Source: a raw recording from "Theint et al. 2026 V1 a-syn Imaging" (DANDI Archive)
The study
The authors inject V1 of Thy1-jRGECO1a mice with alpha-synuclein pre-formed fibrils, which seed aggregates, or a control solution, and image the awake mice through a cranial window over the following months, as a model of early Lewy body dementia.

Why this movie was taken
It is one of many recordings, made to compare spontaneous and visually evoked activity. This is awake, head-fixed mouse 284, upper layers of V1, 5 months after injection; which injection it got is not stated. jRGECO1a, a red calcium indicator, brightens when neurons and their processes fire; it does not report aggregates. By protocol, gratings drifting in one of 8 directions were shown to the opposite eye for 1 s, with 3 s of gray screen between; onset times and directions are not in the file. Left: fluorescence. Right: same field, rise above each pixel's 30th percentile in this clip (dF/F), black 0% to white +61%; its faint flickering grain is photon noise. 150 frames, 0 to 59.6 s, 0.4 s apart, each averaging 4 raw frames (10 Hz), so fast events are blurred. Excerpt of a longer recording (raw frames 550-1149 of 1500). Frames rigidly aligned; motion in depth remains; bleaching uncorrected. Pixels 1.1 µm.

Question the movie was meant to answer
Which cells or processes change in fluorescence during grating viewing, when, and how often?

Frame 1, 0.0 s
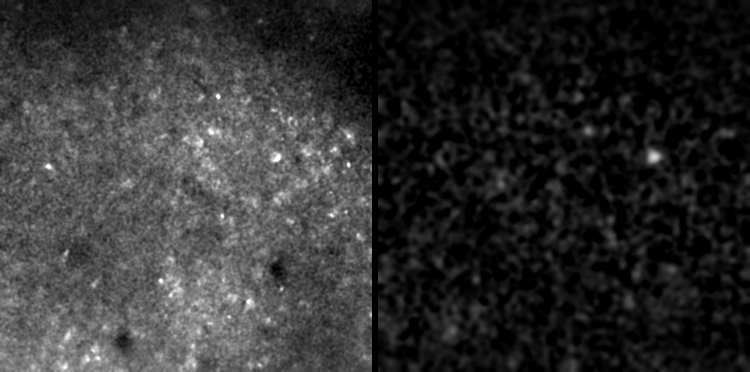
The tissue is upper-layer V1 of an awake mouse, where neurons lie in a dense felt of dendrites and axons. Thy1-jRGECO1a lines express mainly in pyramidal cells [PMC6181368], so most of the signal probably comes from excitatory neurons. When such a cell spikes, calcium enters through voltage-gated channels, binds the indicator and brightens it. In these lines the visual cortex signal halves about 110-180 ms after the last response peak, in anaesthetised mice [PMC6181368], so most of a rise can vanish within one 0.4 s step. In healthy V1, many neurons prefer particular grating directions, so each stimulus should recruit only a subset; locomotion and arousal also modulate firing. The recording asks how this activity fares five months after injection, though neither treatment nor aggregates can be read from it.

At this moment the network is mostly quiet, with one clear exception: a compact structure, roughly 10 µm across, already stands well above its own baseline. It is probably a small soma or a thick dendrite cut across, caught during or just after firing. A second bright spot nearby is only faintly raised. Other bright puncta show no clear rise, so their brightness reflects resting fluorescence, not current firing. The diffuse neuropil shows no coordinated rise. Dark round gaps are probably vessels. With stimulus onset unknown, this activity could be evoked or spontaneous.

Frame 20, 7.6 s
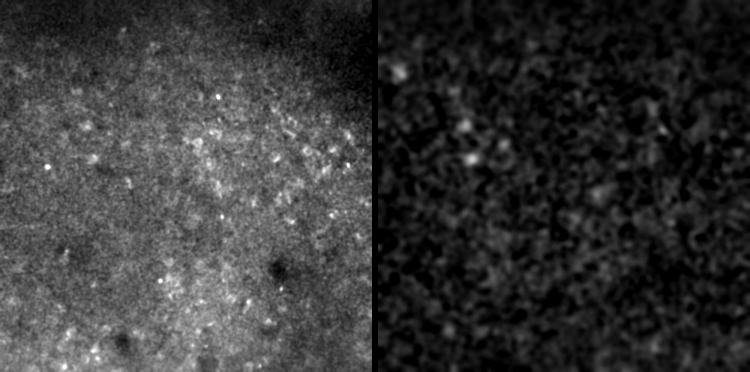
The network is firing sparsely, with the active set changing from second to second. The cell lit at the start stays raised through 0.8 s and has lost most of its rise by 1.2 s, when a neighbouring pair brightens weakly. Two cells at the field's edge rise at 1.6 s, and at 2.0-2.4 s other cells take over, including a strong responder. The first cell then returns for a longer episode from 2.8 to 5.2 s, strongest at 3.2 and 4.8 s. An episode that outlasts several half-decays of the indicator implies repeated bursts, not slow clearance. By 7.6 s four different cells near the 2.4 s responder are raised. The rises stay confined to compact, cell-sized profiles, and several bright structures have dim centres, as somata do when indicator is excluded from the nucleus, so the first active structure was more likely a soma than a dendrite.

The 2.4 s responder, at baseline at 4.0 s, returns at 6.4 s. That spacing matches the 4 s stimulus cycle, but one repeat cannot separate evoked from spontaneous firing.

The field-wide dip at 6.4-7.2 s is diffuse, so reduced dendritic and axonal calcium is a likely cause; a small motion in depth is not excluded.

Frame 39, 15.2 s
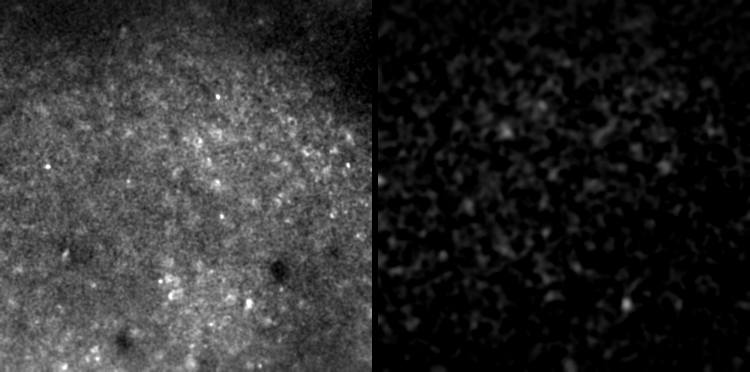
The network now alternates between recruitment of several cells and near silence, each time with a different set, while one neuron keeps time with the stimulus cycle. Five scattered cells fire strongly from 8.4 to 9.2 s, joined more weakly by the cell lit at 0.0 s, and have almost entirely faded by 10.0 s. A broader group appears at 10.8 s with raised neuropil; two of its members in the right half stay active until 11.6 s, and one of them until 13.2 s. Another group fires at 12.8 s, mostly elsewhere, and has faded by 13.6 s. One of its strong members had fired at 0.4-0.8 s.

The 2.4 s responder fires again at 10.0-10.4 and 14.0-14.4 s, so it has now risen in four successive 4 s cycles. An edge cell rises at 10.0 and 14.0 s too. This makes a visually driven response probable for these two cells. The 8.8 and 12.8 s groups come more than 1 s before those rises, so if the rises mark the gratings, these groups fired mostly during gray screen and may be spontaneous. The strongest 8.8 s responder is active again at 14.8-15.2 s, also off that rhythm. The brief field-wide dips at 14.4 and 15.6 s suggest quieter neuropil, although motion in depth is possible.

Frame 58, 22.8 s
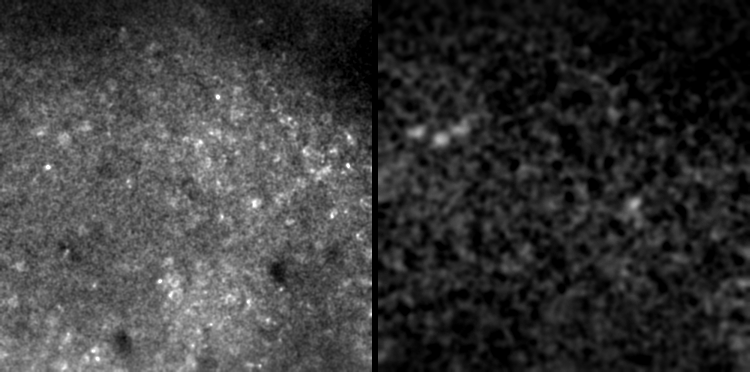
The network stays sparse and mostly weak until 20.4 s, but the repeating neuron still fires with each 4 s cycle. The cell lit at 0.0 s rises alone at 16.0 s, and the field is almost silent at 15.6 and 16.8 s. At 18.0-18.4 s the repeating neuron brightens strongly while an edge cell rises moderately. At 22.0-22.4 s it responds for the sixth cycle in a row, less strongly. That regularity is much better explained by the gratings than by chance.

A lower-field cell fires at 19.6-20.0 s. At 20.4 s about half a dozen scattered cells fire together, three of them strongly, including the 0.0 s cell, which peaks at 20.8 s. They have nearly gone by 21.6 s, so these were bursts lasting about a second. They fall between two rises of the repeating neuron, so they are probably spontaneous or only loosely tied to the stimulus.

At 22.8 s, just after the repeating neuron's peak, three neighbouring somata brighten together, and a separate cell, weakly raised at 19.2 s, returns. Much of the neuropil is also raised, perhaps reflecting widespread dendritic and axonal input during arousal, movement or the visual response. A change in focus could contribute, so the trio's shared firing is probable but not certain.

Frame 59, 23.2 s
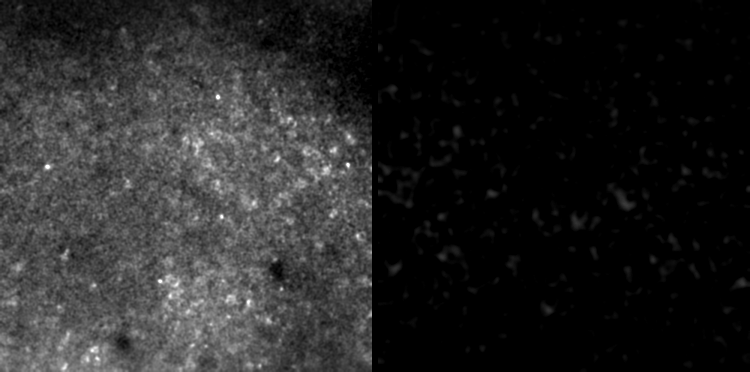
The three neighbouring somata and the neuropil lose their raised calcium together, and the network falls to one of its quietest moments. The trio, clearly raised at 22.8 s, sinks almost to baseline in one 0.4 s step, while most of the neuropil drops to or below its own baseline. This speed does not require brain movement: in Thy1-jRGECO1a visual cortex the signal halves in about 110-180 ms [PMC6181368], so if spiking stops, only about a tenth to a fifth should remain one step later. The third soma and the separate cell keep just such weak traces, barely above the flicker.

The outlines of inactive structures change no more than between other successive frames, and the very bright puncta persist, so no shift in depth is evident, though a small one cannot be excluded. The loss is spread through the diffuse neuropil, as expected if a brief, widespread volley of dendritic and axonal input at 22.8 s has ended. This leaves the trio's shared firing more credible. No cell clearly starts firing now.

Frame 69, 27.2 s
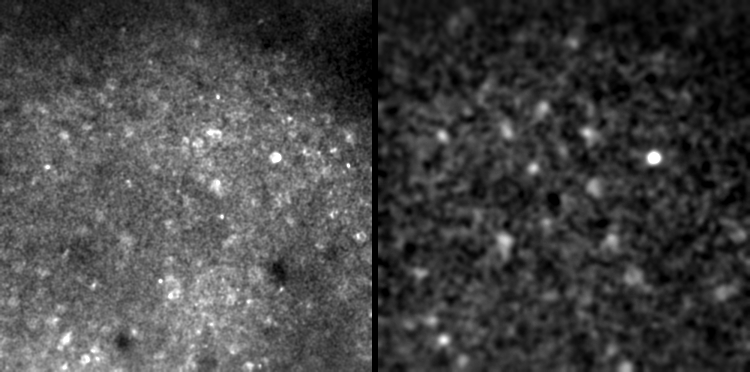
The network returns to sparse firing before many profiles brighten together at 27.2 s. One upper-field cell fires at 23.6 s. Another cell peaks at 24.0 s and is almost gone by 24.4 s, when the cell lit at 0.0 s rises strongly beside a weaker one that is still faintly raised at 25.2 s. At 25.6 s an edge cell fires, and at 26.0 s the repeating neuron responds strongly, partly decaying by 26.4 s. This is its seventh successive 4 s cycle, and the edge cell led it by about 0.4 s, as it did at 1.6 and 21.6 s. Both are therefore probably driven by the gratings; the 24.4 s pair is not on that phase.

At 27.2 s some twenty scattered profiles rise with the neuropil, the broadest recruitment so far, about 1 s after the repeating neuron's peak. The 24.4 s cell had begun to rise again at 26.8 s and is now brighter than before, so it very probably fired again. Many weaker rises may also be real, because inactive structures look no more altered than in other steps. Arousal, movement or a late effect of the grating could recruit many cells together, and a small focus change could add to the weakest.

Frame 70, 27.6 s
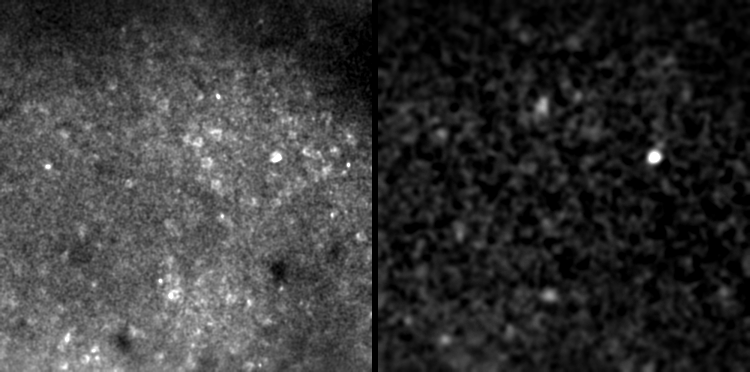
One neuron keeps firing while most of the group recruited at 27.2 s falls silent. The strong responder stays near the top of the range. Because jRGECO1a in these mice halves in well under 0.4 s, calcium left over from an earlier burst would have mostly gone, so its spiking probably continued into this step.

Most of the other raised profiles drop to the level of the flicker within this single step, and the neuropil falls with them. That is the expected decline when short bursts end together, and it does not by itself point to movement. The outlines of inactive structures remain as similar as between most frames, so the 27.2 s event was probably a brief, widespread activation; a small change in depth could still have shaped its weakest members.

One profile in the upper field stays moderately raised, and two others keep only weak traces. A ring-like soma lower in the field is newly, modestly raised; weak firing or a focus change could explain it.

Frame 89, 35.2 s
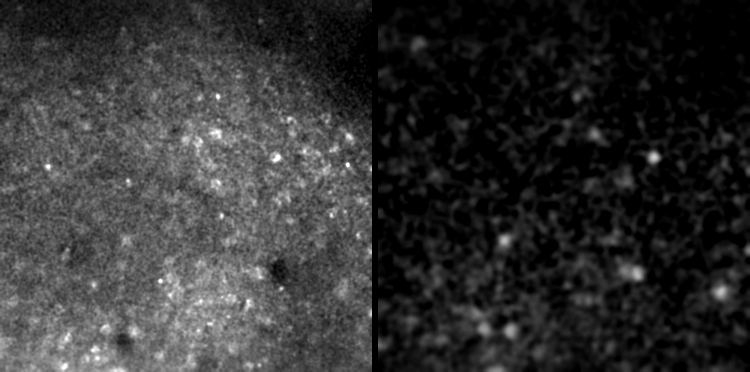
The network alternates between near silence and small bursts, then several neurons become active together at 35.2 s. The strong responder is back at baseline by 28.8 s, within 1.2 s, but fires again at 29.2-29.6 s beside another cell. At 30.0-30.4 s one soma is moderately raised beside a weaker neighbour. Almost nothing stands out at 28.8, 31.2 or 32.8 s, yet between the last two a pair of widely separated upper-field cells fires strongly, one from 32.0 s and the other at 32.4 s. At 34.0 s two separate cells rise modestly over slightly brighter neuropil.

The repeating neuron rises weakly at 30.0-30.4 s and strongly at 34.4 s, so it has not missed a 4 s cycle. Quiet frames between its rises do not weaken the link to the gratings, because most of each cycle is gray screen.

At 35.2 s the strong responder returns, moderately, with a handful of others mostly in the lower field. Its own rise is probably real firing, because the neuropil around it stays dark. The lower-field group is less certain: nearby structures look streaked, so some movement is likely around this time. The group begins just under a second after the repeating neuron's rise.

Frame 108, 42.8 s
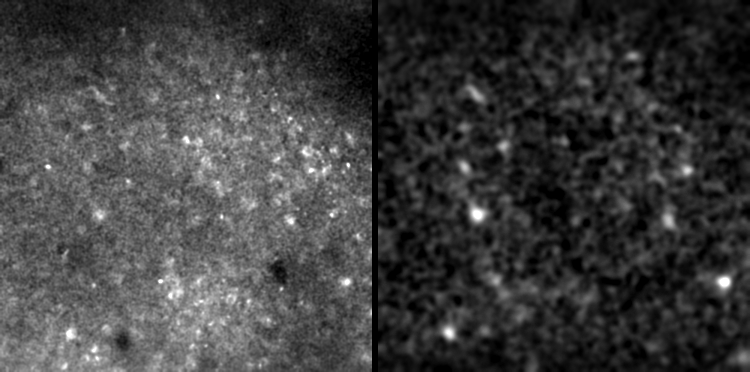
Part of the same ensemble fires twice. Most of the 35.2 s group has faded by 36.4 s, though the strong responder stays modestly raised until about 37 s, and a mostly different set is active at 37.6 s. At 38.8-39.2 s three of the lower-field 35.2 s cells are raised again together, strongest at 38.8 s, alongside new cells; one of the three had been active since 36.8 s. Their return makes real firing at 35.2 s more likely than my earlier note allowed, though similar movement could recur.

The repeating neuron responds weakly around 37.6-38.4 s and strongly at 42.0 s. The two ensemble events thus follow its rises at about the same interval, which fits a late or indirect effect of the grating. They lie at a different phase from the 8.8 and 12.8 s groups, so a spontaneously recurring ensemble remains plausible.

Another set fires at 40.0-40.4 s, and the network is almost silent at 41.6 s. At 42.8 s, just after the repeating neuron's response, three widely separated cells brighten strongly; one was weakly active at 37.6 s. An elongated profile, perhaps a dendrite, returns after its 40.0-40.4 s rise. The neuropil rises too, so arousal or a visual response may be spreading, and focus may add to the weaker signals.

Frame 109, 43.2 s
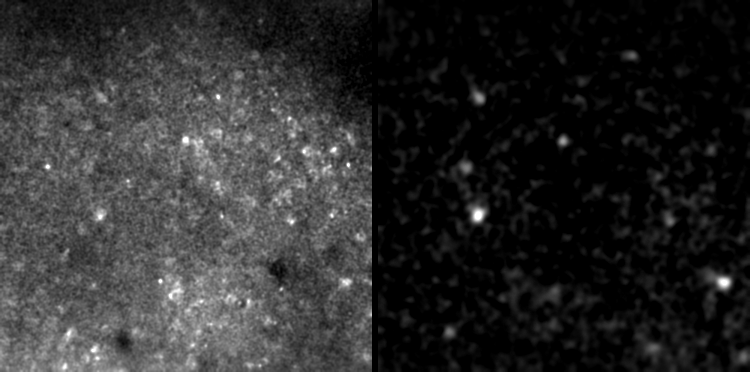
Two of the three strongly active neurons keep firing while the rest of the apparent activity ends. Both stay near the top of the range across this 0.4 s step even as the surrounding neuropil falls to baseline or below. Calcium from a finished burst would mostly have cleared in that time, since the indicator halves in about 110-180 ms in these lines [PMC6181368], so continued spiking is the better explanation.

The third cell drops to a weak trace, and several moderate profiles fade or vanish, as expected when their bursts stop. Inactive structures keep their outlines as well as between most frames, so brain movement need not explain the loss, though a slight shift cannot be ruled out. The broad neuropil rise at 42.8 s may therefore have been a genuine, brief volley of input, whether from arousal or the visual stimulus.

One bright punctum in the upper field is newly, moderately raised; a brief burst or better focus could explain it. The elongated profile now appears as a compact spot, which leaves its identity as a dendrite uncertain.

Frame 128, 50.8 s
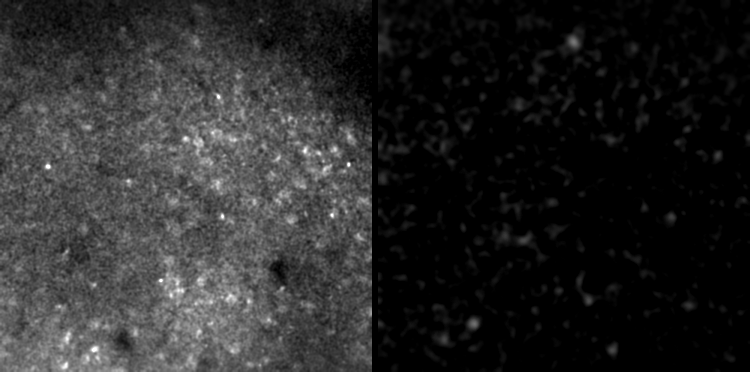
The network hands activity from one small set of cells to another, then drifts into weak, scattered firing. The two neurons still strongly lit at 43.2 s dim by 43.6 s and are back at baseline by 44.4 s. By then the lower-field cell that was strongest at 8.8 s is again among the brightest, with a more moderate partner nearby, and both are gone by 45.6 s. The surrounding neuropil rises only slightly, so a real burst is more likely than a focus change. A cell near the left edge, active at 4.4 s, fires at 45.2 s.

The grating-linked pattern continues through this sparse activity. The edge cell fires at 45.6 and 49.6 s, and the repeating neuron follows at 46.0 s and, less strongly, at 50.0-50.4 s. A lower-field cell brightens strongly at 46.8 s. At 47.2 s one of the two 43.2 s neurons returns, moderately, with the cell lit at 0.0 s and a few weaker ones; the other neuron stays silent, so this repeat may be spontaneous. A single upper-field cell brightens at 48.4 s over raised neuropil.

By 50.8 s only a few weak profiles remain. Much of the neuropil sits at or below baseline, probably from less synaptic input, though a small depth shift is possible.

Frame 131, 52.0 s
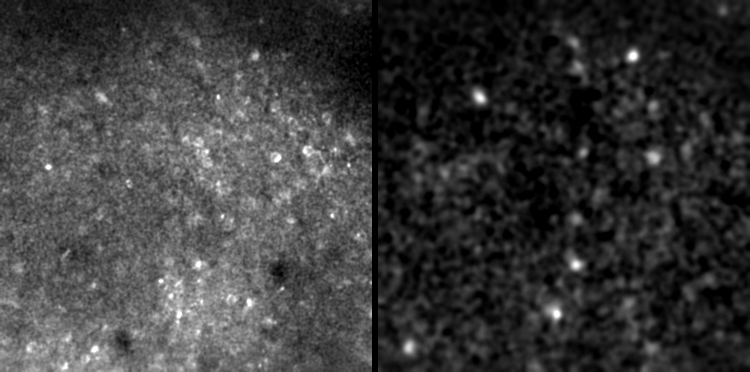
A scattered group of neurons becomes active within 0.4 s, after the network drops to near baseline at 51.2 s, and its membership changes over the next step. At 51.6 s more than ten cell-sized profiles rise, widely spread, with the neuropil. By 52.0 s one upper-field cell remains strong and climbs further, and another, at the location of the earlier elongated profile, has also climbed, so both probably kept firing. The cell lit at 0.0 s starts strong and fades partly, as expected after a shorter burst. Two lower-field cells brighten as others disappear: one grows from a weak trace, the other is newly bright. These staggered time courses suggest bursts offset by a few hundred milliseconds.

The neuropil jumps in one step, but inactive structures keep their usual outlines, so a real, widespread input is a better explanation than a large depth shift. One-frame responders remain less certain than the persistent ones. The group starts more than a second after the repeating neuron's last rise at 50.4 s, so it is not a prompt response at that neuron's phase; a late effect of the stimulus, arousal or spontaneous firing could have recruited it.

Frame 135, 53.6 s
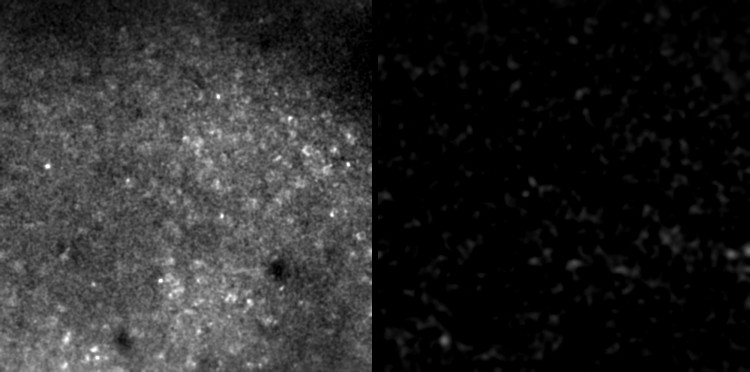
The scattered ensemble breaks up cell by cell, and one lower-field neuron outlasts the rest. By 52.4 s the upper-field cells have dimmed, one almost to the level of the flicker, and by 52.8 s they are gone, as expected when short bursts end and calcium is cleared. A cell near the lower edge instead peaks at 52.4 s before fading, which supports the offset bursts I proposed.

The persistent neuron dims at 52.4 s, is strong again at 52.8 s and remains moderate at 53.2 s. With an indicator this fast, the second rise is best explained by a second burst. It comes well before the next expected rise of the repeating neuron, so sustained drive by a grating is less likely than spontaneous or recurrent firing. The same cell fired repeatedly at 8.4-9.6, 20.4-20.8 and 44.0-45.2 s. A neighbour to its lower right brightens only at 52.8 s, so its firing is less certain.

At 53.6 s almost the whole field, neuropil included, falls below baseline in one step, and the persistent cell drops to a trace. Fast calcium clearance after a shared pause in input could explain both; inactive structures show no clear shift in depth.

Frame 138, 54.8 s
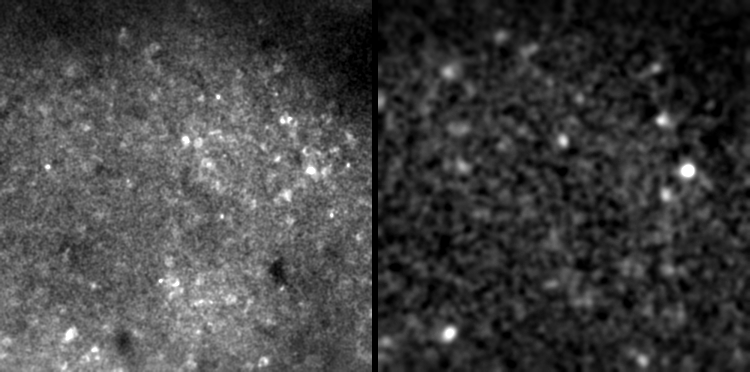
The network goes from nearly silent to broadly active in one 0.4 s step at 54.8 s, just after the repeating neuron's latest response. A lower-field neuron rises at 54.0 s and leaves only a trace at 54.4 s, while the repeating neuron in the upper field goes from weak to moderate and has gone by 54.8 s. That is its fourteenth response in fourteen successive 4 s cycles, the strongest evidence here for a neuron driven by the gratings. Responding in every cycle, it is not sharply selective for direction if the directions varied as the protocol says.

At 54.8 s one neuron nears the top of the range, a second is strong in the lower left, far from the 52.8 s persistent cell, and several others rise moderately. The two strongest probably fired, because they far exceed the neuropil rise, and both were also active at 12.8 s and 42.8 s. A depth shift could add to the weaker responses, but inactive structures give no strong sign of one.

This surge comes 12 s after that at 42.8 s and 32 s after 22.8 s, both whole stimulus cycles, and all three follow the repeating neuron's rise by under a second. Gratings could therefore trigger firing, movement or both, though broad events at other phases make coincidence possible.

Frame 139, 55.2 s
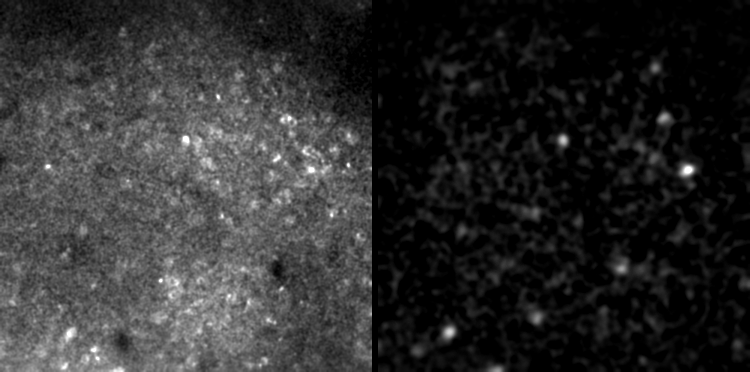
A small core of neurons keeps its calcium raised while most of the broad surge ends, so continued firing is well supported for only a few cells. The strongest neuron stays near the top of the range, and the lower-field neuron fades only partly. Three moderate upper-field cells also persist, one of them dimmer, although the neuropil around them falls to baseline or below. Calcium left from a finished burst would fall to about a fifth or less in this step, so these cells probably spiked on.

The neighbour just below the strongest neuron, and several upper-field profiles, drop to the flicker in this one 0.4 s step. That is what short bursts should look like with this indicator, which halves in about 110-180 ms in these lines [PMC6181368], so the loss does not argue against real firing at 54.8 s. Inactive structures look no more altered than usual, as at 43.2 s, although a small depth shift could still affect weak signals.

Two lower-field profiles and one at the lower edge are newly, moderately raised against this falling background. They could be late-firing cells, though better focus is possible.

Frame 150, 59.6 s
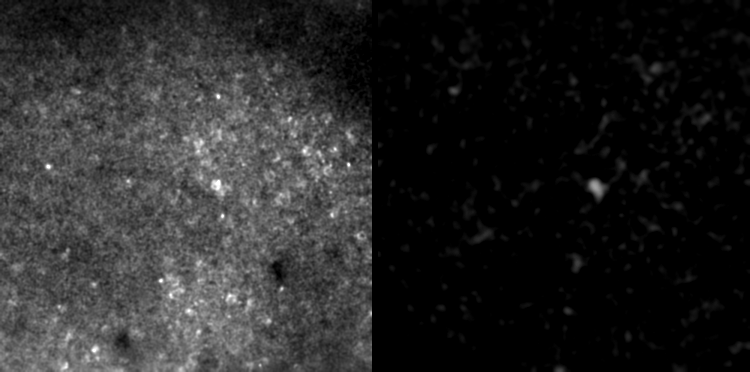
The network passes its activity to new cells, falls almost silent, and ends with one central structure outlasting a small last burst. By 56.0 s the strongest 55.2 s neuron has only a weak trace, while one of the lower-field profiles newly raised then is brighter still. This makes late firing more likely there than a focus change alone, although the neuropil also rises. At 56.8 s the soma that was raised at 30.0 s nears the top of the range beside a moderate, elongated profile; both are at baseline by 57.2 s, as expected after short bursts.

Only weak rises remain at 57.6 and 58.0 s, near the right edge and at the repeating neuron. They fall on its usual phase, so this fifteenth cycle probably brought a weak response and does not break the link to the gratings. The field is quiet at 58.4 and 58.8 s.

At 59.2 s the elongated profile's location brightens strongly, with two or three other structures. At 59.6 s it is still moderately raised alone, while the surrounding neuropil lies mostly at or below baseline. Repeat firing of the same neuron or process is therefore likely, and it also fired at 40.4 s. Its 2.4 s spacing does not match the stimulus cycle.

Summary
Pyramidal neurons, probably the main source of the jRGECO1a signal, fire sparsely here. Spikes admit calcium, cells brighten, and most rises fade within a step or two of 0.4 s. That fits a half-decay of about 110-180 ms in Thy1-jRGECO1a visual cortex [PMC6181368]. Activity passes between small, mostly different sets of cells, separated by near silence (15.6, 16.8, 28.8, 31.2, 41.6 and 57.2 s). Scattered groups rise at 8.4-9.2, 10.8, 12.8, 20.4, 35.2 and 38.8-39.2 s. The cell lit at 0.0 s is one of the most active: it fires again at 2.8-5.2, 20.4-21.2, 24.4, 26.8-28.0, 29.2, 35.2, 44.0 and 51.6-52.4 s, among others.

Against this irregular background one upper-field soma rises once in each of the 15 stimulus cycles, at about 2.0-2.4 s and every 4 s after, weakest at 58.0 s.

Broad rises including neuropil occur at 10.8, 22.8, 27.2, 42.8, 51.6 and 54.8 s. Several collapse in one step, but that is the speed expected of this indicator, and inactive structures do not change more than usual. They are probably brief, widespread activity, although small motion in depth is not excluded. Cells that outlast a collapse (27.6, 43.2 and 55.2 s) probably kept spiking. Neither treatment nor aggregates can be read from this.

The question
The movie answers much of this. Compact, mostly soma-like profiles change, plus a few elongated ones, possibly dendrites. Although onset times are missing, a subset is locked to the 4 s stimulus cycle. The upper-field soma responds in every cycle; an edge cell leads it by about 0.4 s and responds clearly in roughly ten cycles. About fifteen sites show such locking, compared with two typically and six at most when the timing of each cycle was shuffled, and most peak 1.6-2.8 s into each 4 s of the clip. A second grating recording from this mouse also shows many locked sites, while a black-screen recording shows almost none. These cells are therefore very probably visually driven. Whether they follow grating onset, motion or offset, and which directions they prefer, cannot be told.

Most other events, including those at 8.8, 12.8, 20.4 and 52.0 s, fall at other phases and may be spontaneous. Many cells rise a few times; counts of weak rises are minimums. Movement could affect some weak signals.

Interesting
1. The soma that responds in every cycle is not sharply direction-selective if directions varied as the protocol says. It could be broadly tuned, or respond to the change in the screen itself. Confidence is high that it is locked to the cycle and low on the reason. Stimulus onset times and directions would give its tuning.

2. More cells are active 2.8-3.6 s into each cycle than during the locked responses just before, and the surges at 22.8, 42.8 and 54.8 s fall there, as do three lower-field cells that rise together at 35.2 and 38.8-39.2 s. A response to grating offset, rebound from suppression, or arousal could explain this. Confidence is low to moderate, since the second grating recording did not show the same excess. Onset times with running and pupil records would separate these causes.

3. Several very bright puncta persist without clear rises, even when the neuropil brightens or dims. They could be jRGECO1a in lysosomes, where it accumulates in other work [PMC4846379, PMC6181368], lipofuscin, or quiet processes running vertically. I am confident that they persist but not what they are. Z-stacks, emission spectra and later lysosomal and phospho-synuclein staining would help.

